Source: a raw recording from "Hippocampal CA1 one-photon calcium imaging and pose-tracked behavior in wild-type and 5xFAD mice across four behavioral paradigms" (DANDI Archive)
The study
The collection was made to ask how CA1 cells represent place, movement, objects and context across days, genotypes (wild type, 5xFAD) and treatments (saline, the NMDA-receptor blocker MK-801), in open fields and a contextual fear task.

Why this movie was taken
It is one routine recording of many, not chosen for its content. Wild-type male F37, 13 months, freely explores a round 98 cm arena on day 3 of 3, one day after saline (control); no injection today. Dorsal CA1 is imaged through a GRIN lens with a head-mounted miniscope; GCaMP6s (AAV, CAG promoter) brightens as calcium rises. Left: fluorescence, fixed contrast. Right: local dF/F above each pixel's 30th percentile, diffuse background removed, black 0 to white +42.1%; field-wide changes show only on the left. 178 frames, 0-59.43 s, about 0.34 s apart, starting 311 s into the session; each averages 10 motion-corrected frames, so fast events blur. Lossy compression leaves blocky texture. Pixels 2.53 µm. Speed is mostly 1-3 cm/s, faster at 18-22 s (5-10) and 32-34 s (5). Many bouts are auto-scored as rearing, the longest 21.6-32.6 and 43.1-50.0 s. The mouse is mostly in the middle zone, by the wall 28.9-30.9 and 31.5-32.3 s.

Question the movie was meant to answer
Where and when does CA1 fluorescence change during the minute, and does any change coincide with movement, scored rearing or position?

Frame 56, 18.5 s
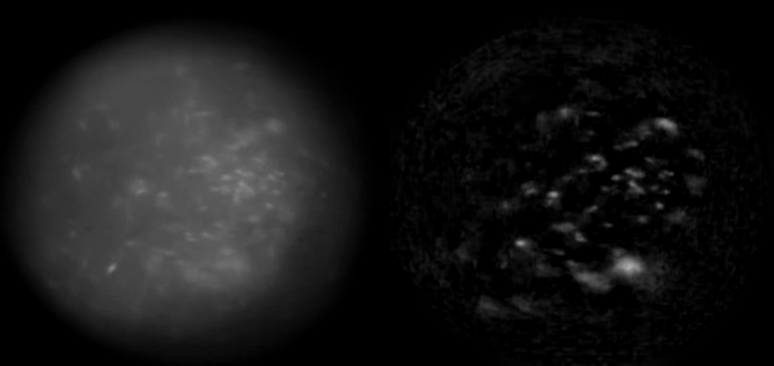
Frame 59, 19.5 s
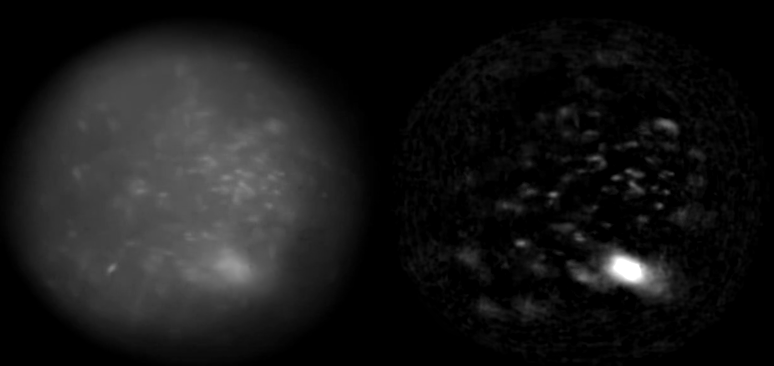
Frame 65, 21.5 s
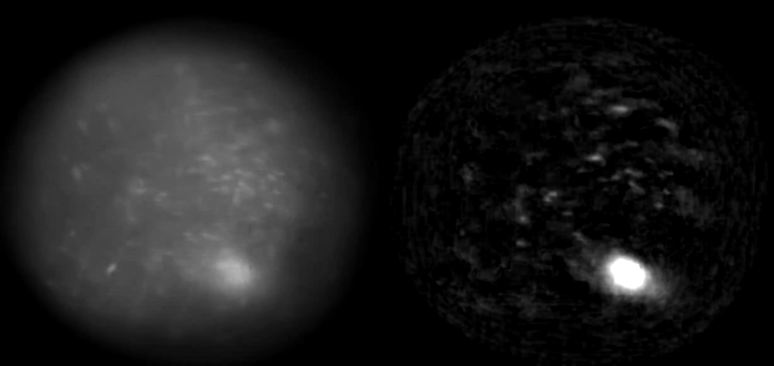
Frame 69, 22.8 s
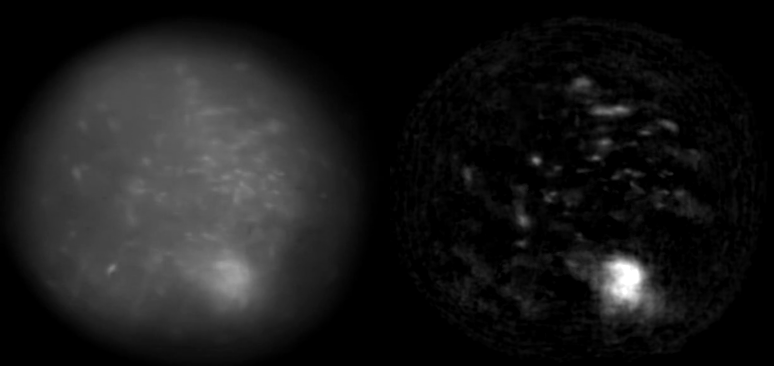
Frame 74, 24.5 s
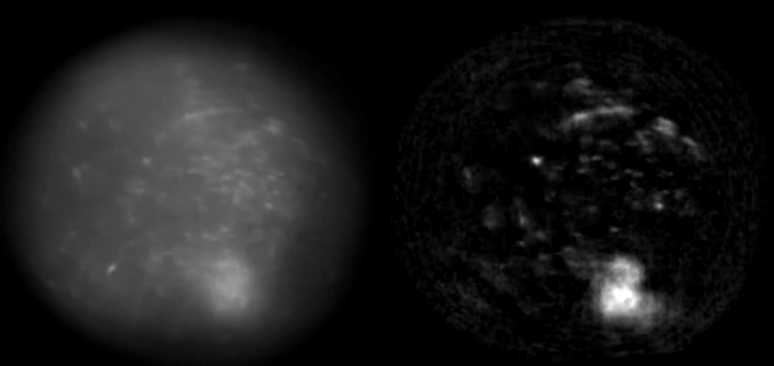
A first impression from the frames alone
Slow calcium event hands over to adjacent tissue, then its first lobe clears from the middle, leaving a hook. Seen: a smooth source surges from about 18 s, plateaus, and loses calcium from 21.8 s while tissue on its lens-edge side rises. The newer lobe leads by 24.5 s and then stops. The first lobe empties in its middle before its far rim, so a hook remains at 25-28 s. Known: CA1 microwaves reported after viral GCaMP expression move at 5-25 µm/s (PMC11265795); the notes estimate 20-35 µm/s here. Inference: this is a small or abortive wave, or a curling front whose tail is the hook. Sequential neuronal groups, astrocyte domains or a vessel shadow are alternatives. The handover is secure; the mechanism is not.

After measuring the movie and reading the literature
Slow calcium rise passes between hippocampal patches
In one event in one control mouse, a broad calcium rise passed over about 5 s into tissue roughly 100 µm away, through at least one intermediate patch, which resembles a published side effect of viral calcium sensors, while the reported hollowing of the first patch was not borne out in the unprocessed images.

Two tests limit this report. The advance-of-rise test cannot separate a travelling front from four fixed groups firing in turn, and nothing available identifies the cells or the cause. All travel results come from one event in one mouse.

What is seen is a large, slow calcium rise near the lens edge that passes into adjacent tissue. In unprocessed, unsaturated, stable fluorescence, the first lobe half-rises at about 18.9 s and peaks at 21.5 s. Tissue about 85 µm away half-rises at 22.3-22.6 s and peaks at 25.2 s. A simple exchange between two places is rejected: the site of fastest brightening goes through intermediate positions, with residuals of 1.4-1.6 px, while two-source models leave 5.7-10.3 px. Tissue in between has its own timing. Against a smooth wave, both ends are synchronous plateaus, and after illumination correction the advance looks like three steps at 30-31 µm/s rather than 22.

The claim that the second lobe stops cannot be tested, because it reaches the dark lens edge.

The claim that the first lobe empties from its middle is not confirmed. In raw fluorescence the supposed hollow half-decays at 26.7 s and the rim at 25.8-25.9 s. After removing estimated glow from the second lobe, the hollow (25.35 s) is still no earlier than the rim (24.94 and 25.36 s). The same test detects an injected 30-50% loss but not 15%, so a shallow hollow remains possible. The processed panel does show the hollow, and a weak hook survives in high-passed raw data. Raw frames show a slowly fading cell-like spot at its top.

Averaging ten frames (0.34 s) and 50 px background subtraction could not create a four-second handover visible in the raw panel. They can sharpen the hook, and averaging plus blur can make separate groups look continuous. The one-minute excerpt hides the onsets of both other broad events in this mouse.

The best explanation, at about 60%, is a calcium microwave of the kind in PMC11265795 (5-25 µm/s, plateau-like, passing through neighbouring groups). Titre is similar, but this event is smaller and, corrected, somewhat faster. Physiological group sequences (20%) and astrocytes (12%) remain. Sustained broad events occurred in 1 of 5 other movies, the same mouse one day earlier; slow travel in 0 of 5. Clear counter-candidates in F36 and F07 were checked and were separate cells or no visible patch. What remains new is one candidate case with another promoter, serotype and microscope.

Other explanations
1. Three or four fixed groups recruited in order without any aberrant wave (for example physiological sequences): 20%. For: dF/F march, plateaus, indistinguishable synthetic four-domain case. Against: very large, dense, seconds-long signal repeated as broad events in this mouse. It overlaps with microwaves in form; only cause separates them.
2. Astrocyte domains or wave: 12%. For: CAG is not neuron-specific (established knowledge), smooth slow signal. Against: no astrocyte shape resolved. Cell type untested.
3. Seizure-like event or spreading depolarisation: 4%. Against: no rhythm, confined. For or unresolved: far-field brightness rose about 20% at the same time, and the neighbouring site (206,282) fell to -18 units afterwards, although a cell in its baseline may explain that. No electrophysiology.
4. Curling or rotating front: under 3%. The fastest-rise site shows no rotation.
5. Vessel shadow as the main cause of the hook: about 5%. No matching fixed dark band seen in the baseline.
6. Motion, averaging or processing as the cause of the handover: about 1%.
Behaviour: lobe 1 coincides with running at 18-22 s and lobe 2 with scored rearing from 21.6 s; n=1, untestable.

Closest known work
PMC11265795 (opened, passages and one long section): nearest. Same: CA1, GCaMP6s, similar titre, slow, confined, plateau-like, passing through neighbouring groups. Differs: synapsin promoter, AAV1/9, two-photon, 200-300 µm, 5-25 µm/s. Left as new: at most one candidate case with CAG/AAV-DJ under a one-photon miniscope in a freely moving mouse.
PMC4770289 (opened, passages): one-photon CA1 imaging in freely moving mice, spreading calcium wave after kainate, 218% rise in the global mean. Differs: convulsant, field-wide.
PMC8775446 (opened, passages): same vector, place cells.
PMC5784157 (abstract only): slow moving source in epileptic hippocampus in vitro.
PMC10998915 (abstract only): GCaMP6s in dentate gyrus causing seizures.

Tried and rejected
My first draft gave the microwave 75% and treated the steady advance as evidence for a front. The positive control showed that four fixed domains give the same result, so that claim is narrowed. Maps without removing the field-wide change misled; redone in a check. A baseline at 13-17 s contained an earlier slow source at (206,282); a quieter baseline was used for checks. The approximate right-panel pipeline matched the real panel (r=0.93) and did not make a hook from smoothed data. Day-to-day registration gave zero shift but the lens edge may drive it. An earlier statement that other mice were simply free of such events is qualified: F36's 108 µm region was checked and looks like separate cells, and F07's single frame shows no patch.

